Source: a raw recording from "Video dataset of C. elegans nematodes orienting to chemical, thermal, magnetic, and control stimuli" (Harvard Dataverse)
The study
The authors film groups of wild-type C. elegans in chemical, thermal, magnetic or control conditions, to compare behavioural strategies during migration. One movie is one assay.

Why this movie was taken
It is one of many repeats, collected so that animal positions could be tracked. It is a control for the magnetic assay: the coils carry the current used for a 0.65 gauss field, but antiparallel, so there is no net field, only any heat or electrical disturbance. Nominally 20-30 day-1 adult N2 worms are placed together in a droplet at the centre of a 10 cm agar square; they can crawl away only once it is absorbed, at an unrecorded time. Single greyscale USB-microscope view, no fluorescent marker; worms are small and bright, and merge when clumped. Only the central ~36 mm is seen, roughly 56 µm/pixel (inferred). 360 frames, 5 s apart, about 30 min (inferred; no timestamps). Body undulations are not resolved, and worms may leave or re-enter view. Background subtraction dims fixed features and long-stationary worms and leaves dark halos around clumps. Fixed marks are of unknown meaning. Assays were randomly rotated.

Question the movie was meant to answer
How do worms move and distribute over time with coil current but no net magnetic field, and is any direction favoured?

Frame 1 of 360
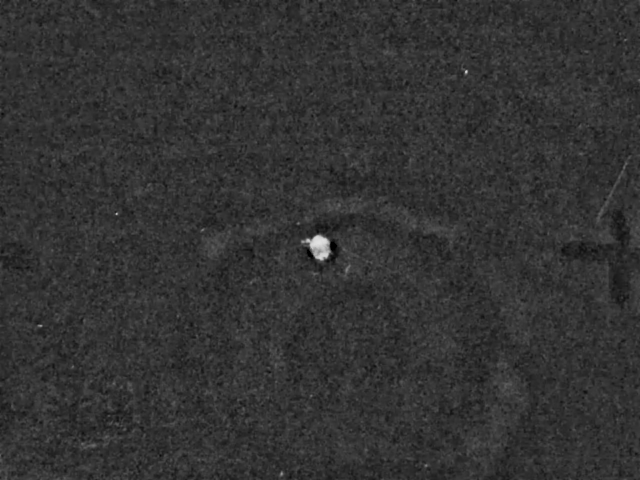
Twenty to thirty (nominally) young adult hermaphrodites are still packed together at the release point, in a single bright mass about 1.3 mm across, little more than one adult body length. Individuals cannot be counted within it. The likeliest reason is the droplet: surface tension at its edge is far stronger than a millimetre-long worm can push through, so the animals probably thrash inside until the agar absorbs the liquid. A short projection on one side may be a worm beginning to emerge or lying at the edge; one frame cannot say which. The few faint specks elsewhere could be stray worms or fixed marks, and only movement will tell.

Once free, a worm crawls on its side, as alternating dorsal and ventral body-wall muscle contractions send bends along the body, driven by motor neurons in the nerve cords. Off food, worms in other studies first search locally with frequent reversals and turns, then over tens of minutes make longer runs. Chemosensory, thermosensory and, as some groups report, magnetosensory inputs through AFD neurons can bias that search. Here the antiparallel current cancels the field, so any consistent directional preference would need another explanation, such as heat, electrical disturbance, contact between worms or chance. No dispersal is evident yet.

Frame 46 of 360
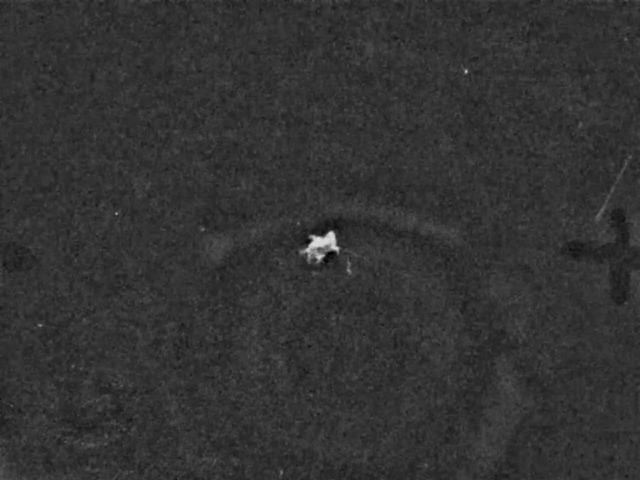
The worms are starting to work loose from one another, but no clear departure is visible after nearly 4 minutes. The mass stays compact and rounded for roughly the first minute and a quarter. Bodies or small bundles then push out of its edge, pull back and reappear elsewhere, until by now the group is ragged, about 2 mm across and thinner in places. Such reshaping needs active bending by living animals, and the angular outline suggests the droplet is draining into the agar and no longer rounding the group. A thin water film probably still holds bodies together by capillarity; in other work the surface tension of surrounding water kept colliding worms attached against their own muscle force (PMC6379388). Social attraction is less likely, because N2 carries the high-activity NPR-1 variant that suppresses aggregation in other studies.

The early side projection vanished without a worm leaving from it. The distant specks have not moved, so they are probably fixed marks. A faint, thin strand beside the group changes abruptly about 50 seconds in, from a short rod to roughly a worm's length, then stays put. A fixed surface mark would not do that, so it is probably a nearly inactive worm or a strand of debris. Projections point several ways, so no direction is favoured yet.

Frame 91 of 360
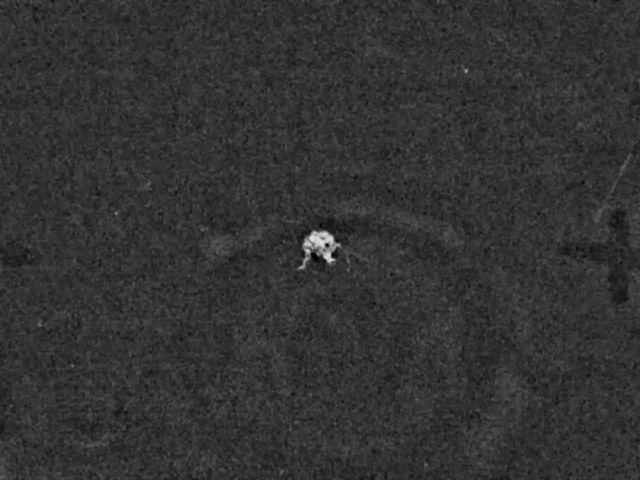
The worms are now making complete excursions out of the group and back, so none has left for good after about 7.5 minutes. In the first, from about 4.5 to 5.5 minutes, a worm or small bundle stretches out beside the faint strand, comes free about 3 mm from the centre and then withdraws. In the second, at 6 minutes, a worm detaches, reaches about 3 mm within 15 seconds and is back at the group's edge some 10 seconds later.

The second worm comes back almost along its outward line, with no visible loop, which fits a reversal; in other studies such backing is driven by the AVA command interneurons and is frequent early after removal from food. Capillary pull from remaining water is a weaker explanation for a worm that had already separated by more than a body length, though it may still draw in animals at the edge. Full detachment also shows that water is no longer an absolute barrier. Gaps between bodies and a worm-length projection show the group still loosening. The faint strand neither moves nor fades. The two excursions left on the same general side, too few to show a preference.

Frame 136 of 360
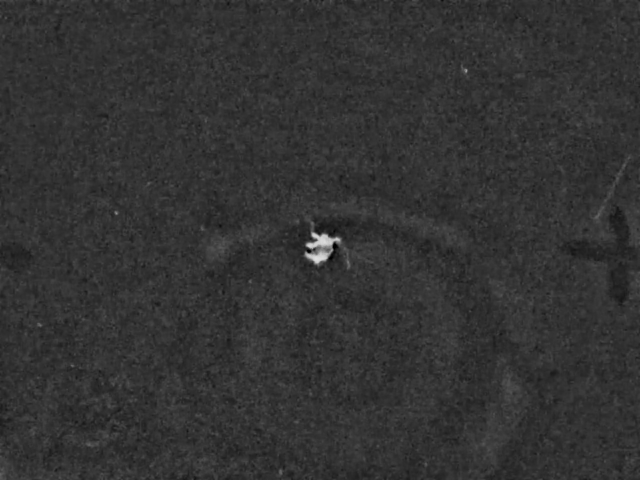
The worms remain together at the release point after about 11 minutes, repeatedly regrouping rather than steadily loosening as I suggested earlier. The long arm of bodies draws back within about 40 seconds, leaving a rounded ring around an open centre. A worm or small bundle then reaches out on that side, nearly separating, but the group is compact again half a minute later. It spreads, narrows into an oblong, and now splays once more, with a thin projection on the opposite side from the earlier excursions. No worm is visibly away from the group.

This cycling fits active bending and crawling by worms still coupled through a thin water film: muscle pushes bodies outward, while capillarity and reversals probably bring them back. The grey interior could be thinly occupied or hold inactive worms dimmed by background subtraction. The faint nearby strand keeps the same place and shape, so if it is a worm, it is hardly moving. No direction is favoured yet.

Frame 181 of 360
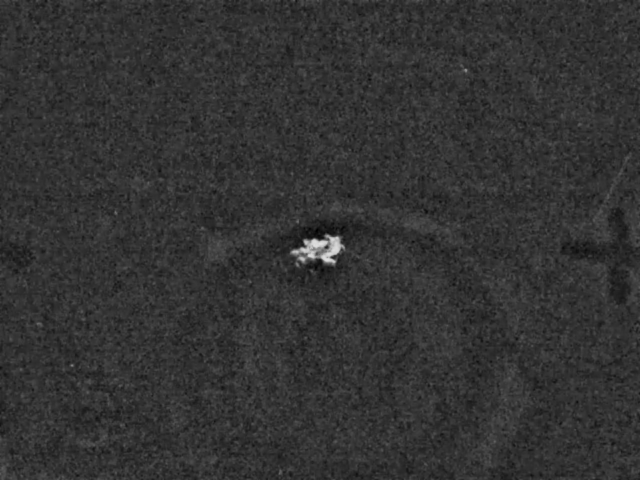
Individual worms now crawl well out of the group and return to it, so none is visibly away at 15 minutes. About 15 seconds after the last note, one detaches on the side where the projection had been. It runs to nearly 5 mm from the centre at 0.1 to 0.2 mm/s, then comes straight back and reaches the edge about 20 seconds later. Within seconds another, or possibly the same animal, emerges on the opposite side. It gets about 6.5 mm out, lingers and turns, and rejoins the group around 13.6 minutes. A third body goes out 2 to 3 mm on another side and is back within about 45 seconds.

Water films cannot pull worms back over 5 mm, so behaviour must matter more than I implied: these round trips are what reversals and sharp turns of local search would produce, although residual odour or moisture could also guide a worm back. The remaining group has stretched to about 3 mm, with bodies splaying.

As the group spreads, its edge reaches the faint strand, which shortens into the mass and is gone by about 14.5 minutes. It may have been a sluggish worm taken back in, or debris dragged along. Excursions in differing directions show no preference.

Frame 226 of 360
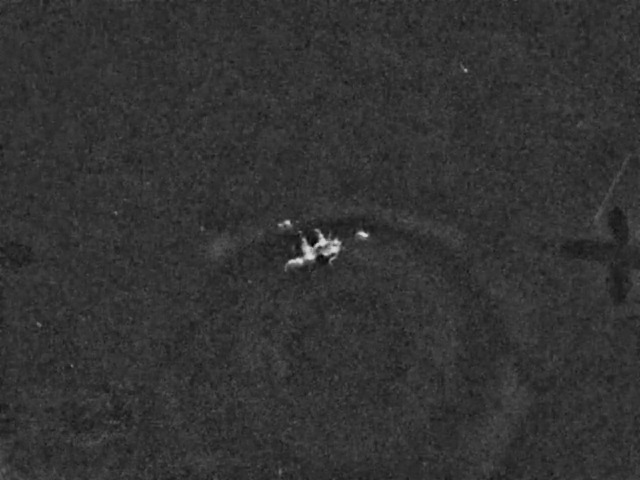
The worms are again breaking out at several edges, but nearly all stay tied to the release point at almost 19 minutes. About 75 seconds after the last note, two separate worms or small bundles lay roughly 3 mm from the centre on different sides. One goes to about 4 mm, then turns and crawls back in; the other curves part of the way round the group, and both have merged with it about 35 seconds after that sighting. An arm of bodies then extends on another edge. The group tightens for over a minute, then splays into thin, branching projections, with two worm-sized bodies now detached 2 to 3 mm out.

This repetition strengthens the case for early off-food local search, with reversals and sharp turns bringing worms back. Residual moisture or traces of food carried in the droplet could also hold them; neither can be seen here. Departures on different sides show no consistent preference.

The faint strand has not reappeared where it lay, so something movable was probably taken into the group rather than a fixed mark being hidden.

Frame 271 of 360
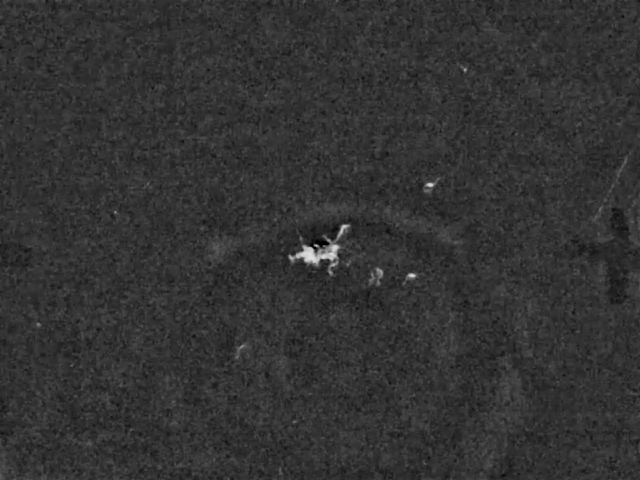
The worms are now dispersing further, and one has already made an uninterrupted run out of view. At about 19.3 minutes a worm pulls free of an arm of bodies and crawls nearly straight outward at about 0.25 mm/s. It covers some 10 mm in 40 seconds and disappears at the field edge, as a sustained forward run would. The group contracts again by 75 seconds after the last note, then opens around a gap and breaks into smaller clusters. A second animal runs out to about 10 mm on another side, stops, and turns back, so that by 22.5 minutes it is near 7 mm. Another leaves on the opposite side and reaches a similar distance. Four or five worm-sized bodies are now roughly 4 to 7 mm away, while most of the mass stays put.

Less water coupling and a gradual shift from local search to longer runs could both explain this; in other work reorientations off food decline over tens of minutes on average, without each worm needing a sharp switch (PMC12310198). One looped shape beside the group is more likely two touching worms that came off together than a single omega turn. The free bodies are too few and too interdependent to show a preference.

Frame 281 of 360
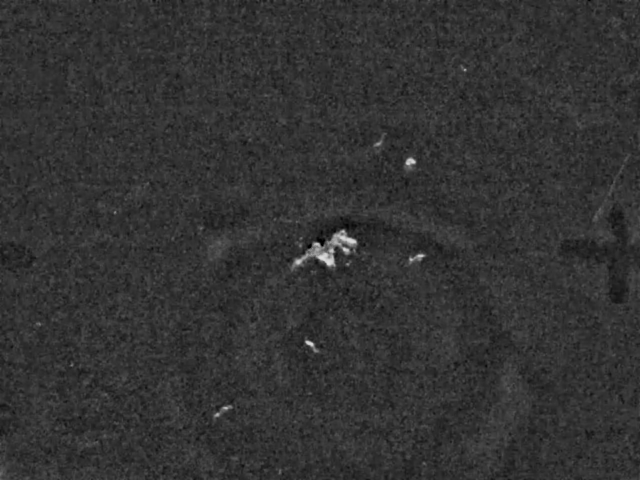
Dispersal is now sustained: five worm-sized bodies or small bundles lie about 5 to 11 mm from the group at just over 23 minutes, although most animals remain in it. The farthest runs outward more than 4 mm in about 25 seconds, roughly 0.17 mm/s, then halts and backtracks about a millimetre. Another moves outward and then back inward. This mix of runs and changes of course is what shifting between local search and longer runs would produce, probably through reversal circuits that include AVA, though head and tail cannot be told apart here.

The touching pair separates early on, and its members go different ways. A worm that detaches to about 3 mm turns back and merges with the group within 15 seconds. The remaining group has re-formed as an oblique chain about 4 mm long. Wanderers lie on several sides, so no preference emerges.

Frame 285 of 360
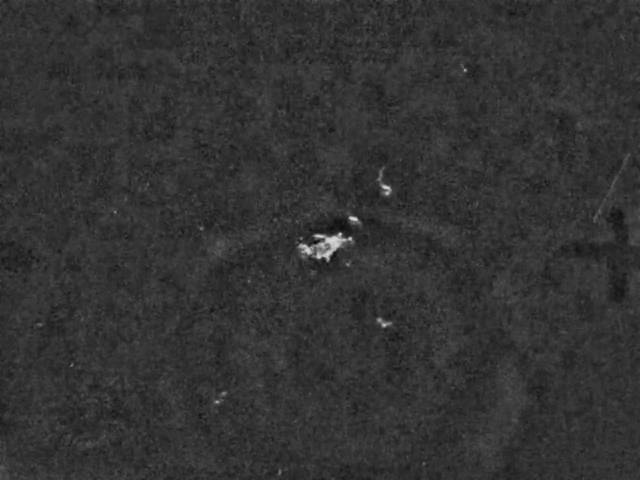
Dispersal briefly turns inward at about 23.7 minutes, with several free worms backtracking for millimetres at once. One crawls roughly 4 mm toward the group at about 0.2 mm/s, reaching its edge but not yet merging. On one side, two worms run inward nearly 3 mm and meet about 4.5 mm out, touching or nearly so. One of them began as a compact ball that opened to worm length, moved slightly outward and then turned back, so it was probably a single tightly bent worm, perhaps in an omega turn.

Chance turns in local search could produce these inbound tracks, as could residual moisture or odours from the group. Against strong attraction, a fourth worm curves past about 4 mm away and keeps going, at nearly 0.3 mm/s. The farthest shuttles within about a millimetre, suggesting reversals. The group shortens to about 3 mm. Several worms stay free throughout, and no shared heading appears.

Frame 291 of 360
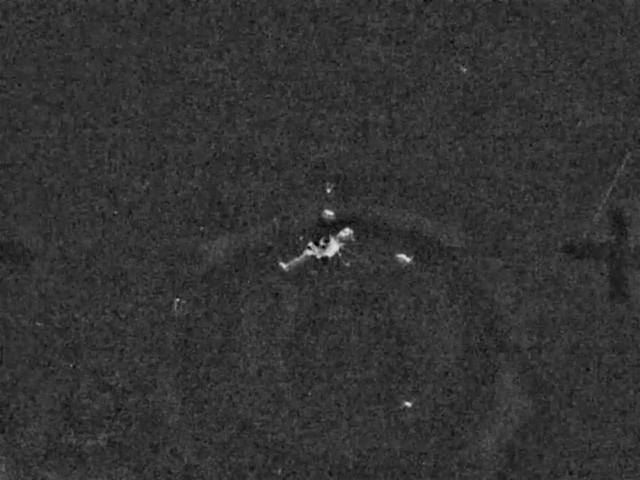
The inward phase was partial: long outward or sideways runs are now under way alongside returns, at about 24.2 minutes. A worm or thin bundle reaching out of the group detaches and crawls to about 4.6 mm from its centre, at roughly 0.15 mm/s, one of the clearest departures so far. The worm that had curved past is probably the one now about 10 mm out, although it drops from view once. The farthest animal stops shuttling and travels about 6 mm along a curved path around the group, near 0.2 mm/s, so it probably entered a forward run, a state promoted by AVB interneurons in other studies.

The inbound worm skirts the group instead of joining, then halts nearby, which argues against strong attraction. The touching pair separates: one continues sideways, while the other reaches the group and probably rejoins. Contact therefore did not hold them together. The group stretches past 4 mm, still retaining most animals, and headings remain mixed.

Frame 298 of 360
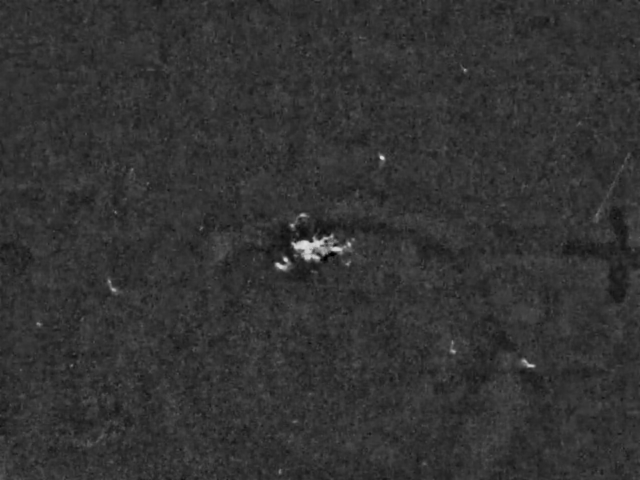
Forward running now dominates among the free worms at nearly 25 minutes, while the group keeps exchanging animals. Three wanderers end about 9 to 14 mm from the group, travelling at roughly 0.2 mm/s. One first veers slightly inward, then turns and runs outward about 4 mm. Another swings through a sharp change of course and covers about 6 mm. A third keeps curving around and outward for about 7 mm. Few interruptions suggest longer forward-run states, though the turning manoeuvres themselves are unresolved. What I called an inward phase now looks more like coinciding individual turns.

Near the group, one worm probably turns back to its edge while another leaves the same side, reaching about 6 mm. The mass gathers from over 4 mm to about 3.4 mm as its trailing arm breaks off as a curled worm or small bundle. Contact or residual moisture may still hold the majority. Runs point several ways, giving no common heading.

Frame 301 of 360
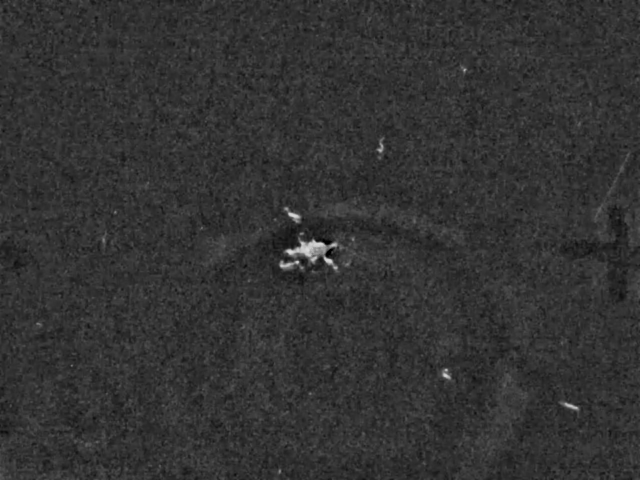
Forward running is breaking up into individual starts and stops at about 25 minutes, so saying it "dominates" was too broad. Of the four far wanderers, only one keeps a steady outward run, at about 0.22 mm/s to nearly 17 mm from the group. Another continues at about 0.17 mm/s, but sideways around the group rather than away from it. A third covers more than a millimetre in the first five seconds, then nearly stalls. The fourth opens from a compact ball to worm length, shifts outward, pauses, then moves back about 0.6 mm, probably a reversal, though head and tail cannot be told apart. Independent switching between run, pause and reversal circuits would explain such unsynchronised behaviour.

The group draws together for about 10 seconds, then splays again with worm-length projections. The curled body beside it extends back toward the mass, while an arched one on the other side straightens, still detached. Most animals stay at the release point, and headings remain mixed.

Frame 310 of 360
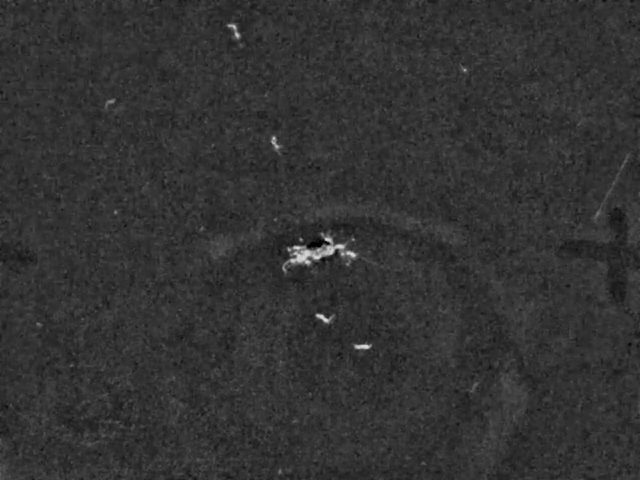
The worms are dispersing and backtracking at once at about 25.8 minutes, and six worm-sized bodies are now clearly free. The farthest animal, whose outward run I called steady, soon turns back and comes in more than 5 mm at roughly 0.12 mm/s. Another returns from about 10 to 6 mm, then heads sideways. Meanwhile a third runs outward to about 13 mm at nearly 0.25 mm/s, and a fourth continues around the group. These opposite courses fit separately timed reorientations, probably through AVA-linked reversal circuits, better than a shared cue.

At the group, three bodies come loose on one side: one, probably the formerly arched animal, runs out to nearly 7 mm and pauses, while the others are soon no longer separate and probably rejoined. A worm also leaves the opposite side, reaching nearly 4 mm. Such departures weaken the case for water holding edge animals, although most still remain in a loosened mass about 4 mm long. No common heading emerges.

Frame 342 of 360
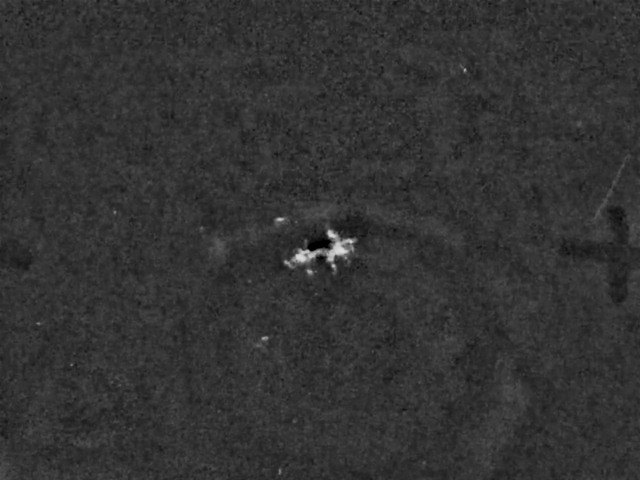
The worms make both full round trips and apparent final departures, and only two clearly free bodies remain at about 28.4 minutes. Around 26.7 minutes five bodies lie 2 to 6 mm out, one of them a wanderer circling back in, and three more lie 13 to 16 mm out, with a core of roughly 2.5 mm. Most of the nearer ones soon rejoin, and the mass again splays over about 4 mm. The most striking return comes from a worm that had reached the field edge about 14 mm away: it turns and crawls all the way back in about a minute, near 0.24 mm/s, and merges. Chance reorientation could do this, as could an odour or moisture cue from the group.

Others look like real emigrants. One crosses a field edge, apparently returns briefly nearby, then goes again. A second heads toward the same corner at nearly 0.2 mm/s and vanishes. A third runs to about 10 mm, shuffles there for around half a minute, then crawls out of view. Fewer visible wanderers therefore need not mean less dispersal.

Long runs and local search still coexist. These probable exits lie along the same and neighbouring edges, too few to suggest a preference.

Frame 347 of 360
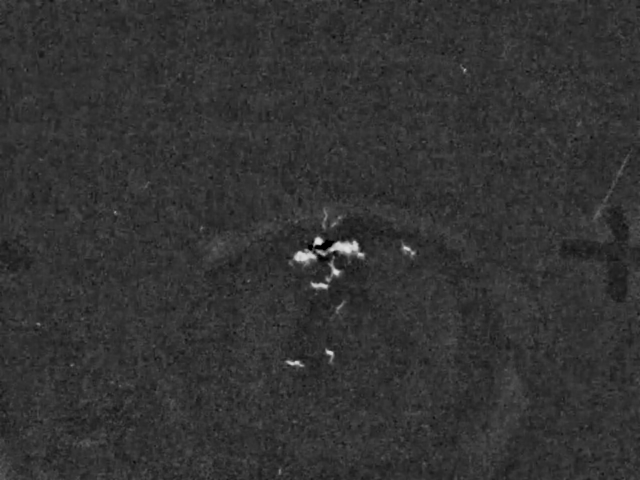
The group sheds several worms almost together at about 28.8 minutes, so the regrouping just described was brief: about seven worm-sized bodies or thin bundles are now detached, against two 25 seconds ago. One leaves and runs outward to about 6 mm, slowly at first, then at nearly 0.3 mm/s, as a worm entering sustained forward crawling would. Another extends from a different edge, detaches and reaches about 4.5 mm at roughly 0.2 mm/s. A third moves out more slowly to about 3 mm. Traffic is still two-way, because the free worm closest to the group turns in and merges within about 10 seconds.

The animal already far out changes shape nearly in place, then travels sideways about 1 mm in five seconds, probably reorienting before a new run. The mass thins to two lobes joined by a narrow bridge. Near-simultaneous departures could be chance, or jostling that triggers touch-evoked escape. Four detached bodies lie on one side, but shared origin and contact make this weak evidence of preference.

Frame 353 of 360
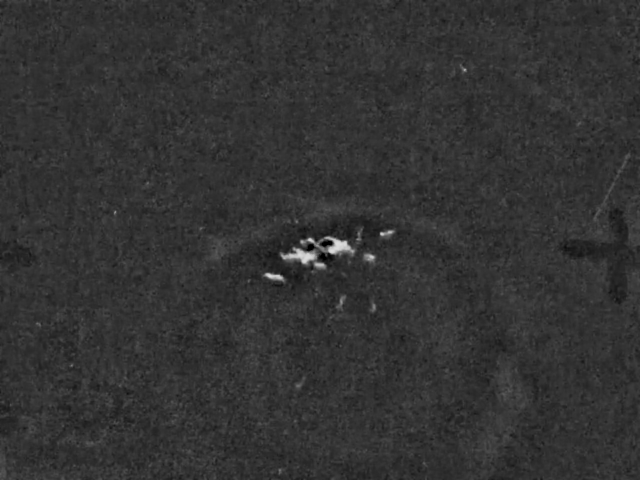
Worms that had just left the group are turning back at about 29.3 minutes, so leaving still does not commit an animal to travel. The runner I described as entering sustained crawling reaches about 9 mm, loops around and comes in by about 2 mm. The sideways mover continues about 2.4 mm at nearly 0.25 mm/s, stalls for five seconds, then heads inward at similar speed. Two nearer worms also go out, turn and return 1.5 to 3 mm.

These changes of course fall within about 10 seconds. Independent turns could coincide, while a vibration or electrical disturbance could trigger reversals together. One looping gradually and another body sliding steadily sideways, at under 0.1 mm/s, argue against a strong shared trigger. Smooth steering and sharp turns use different motor patterns, but undulations are unresolved.

The two thin bodies on one side probably rejoined, while others detach nearby, leaving seven or eight free. No common compass heading emerges, since inward tracks come from different sides.

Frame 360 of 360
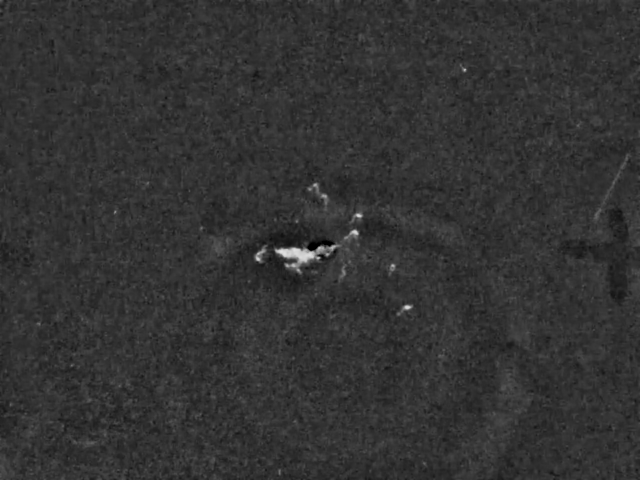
Most worms still occupy the release point as the movie ends at about 29.9 minutes, while the free animals keep switching course independently. The farthest worm, seen turning inward before, does not rejoin. It crawls about 8 mm at roughly 0.23 mm/s, swings past the group at 5 to 6 mm and starts outward again, so an inward heading need not mean attraction. Another runs in about 2 mm over 10 seconds, then halts as a compact body short of the group, perhaps pausing or bending to turn.

Elsewhere two bodies meet and form an arched, touching pair, and one nearby body rejoins the mass. An arm of worms extends, and at least one animal comes free from its tip. A zigzag body, one bent worm or two touching, skirts the group before moving out to about 3.4 mm. Such unsynchronised turning further weakens a shared trigger.

Local search, contact and residual moisture remain plausible reasons for staying. These samples reveal no consistent direction, but counting exits and tracks is needed to exclude a weak bias.

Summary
Crawling *C. elegans* combine runs, driven by alternating dorsal and ventral muscle bends, with reversals and turns. Switching between these states, in other studies through circuits including AVA and AVB, determines whether a worm searches locally or travels. Here the animals began packed in a mass about 1.3 mm across, probably held by the droplet's surface tension. From about 1 to 15 minutes they loosened the mass, reached out and regrouped. Round trips reached about 3 mm by 6 minutes and 6.5 mm by 13 minutes, and the worms were seen coming back, so water no longer held every animal. One worm ran straight out of view at about 20 minutes. Dispersal strengthened from about 22 minutes, from usually one or no worms more than 2.5 mm out to four or five, with runs near 0.2 mm/s reaching 17 mm. Worms also turned back, circled the group or rejoined it, one from the field edge 14 mm away. At least four probable exits occurred by 28.4 minutes, yet most visible animals were still near the release point at 29.9 minutes. Draining water and a decline in reorientations, which in other work can be gradual rather than a switch (PMC12310198), probably both contributed; the movie cannot separate them.

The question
This movie answers the question partly. With current but no net field, worms stayed clustered (frames 1 and 181), then dispersed late and individually while most remained central (frames 285, 310 and 360). I saw no consistent direction: free worms lay on several sides at frame 310, and inward and outward tracks mixed afterwards. Early trips were one-sided for a time but shifted side, one exit near frame 241 was on the opposite side from the three near frames 325 to 340, and temporary groupings, as at frame 347, shared an origin and contacts. A small bias remains possible because few worms travelled far, identities were lost, exits were few and release time is unknown. Three other current controls also kept animals near the centre to the end, so this retention is not peculiar to one assay. One no-field control had emptied its centre by about 24 minutes, but with unknown release times that single contrast cannot show whether current, heat or electrical disturbance altered behaviour.

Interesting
First, the group repeatedly contracted and splayed, as around frames 136 and 271. Capillarity, contact or reversals could cause this; water's surface tension can hold worms together against their muscles (PMC6379388). I am confident of the reshaping but not its cause; comparing drier and wetter agar, and paralysed worms, would separate passive pull from movement.

Second, most worms stayed after others could leave, and several returned over 5 to 14 mm, although N2 normally aggregates weakly. Moisture, carried-over food or local search could be responsible. Social attraction is less likely, since some passing worms did not join, but it is not excluded: N2 hermaphrodites are attracted to some indole ascarosides (PMC3254649). Confidence in the cause is low. Washing worms more thoroughly, releasing them singly and testing *npr-1* and *daf-22* mutants would help.

Third, several worms left almost together near frame 347, and several changed course within about 10 seconds near frame 353. Chance, touch-evoked escape or vibration could explain this; a common trigger is doubtful, given unsynchronised movement elsewhere. Tracking many repeats against shuffled event times, with vibration and current recorded, and testing touch-defective *mec-4* mutants would distinguish these.

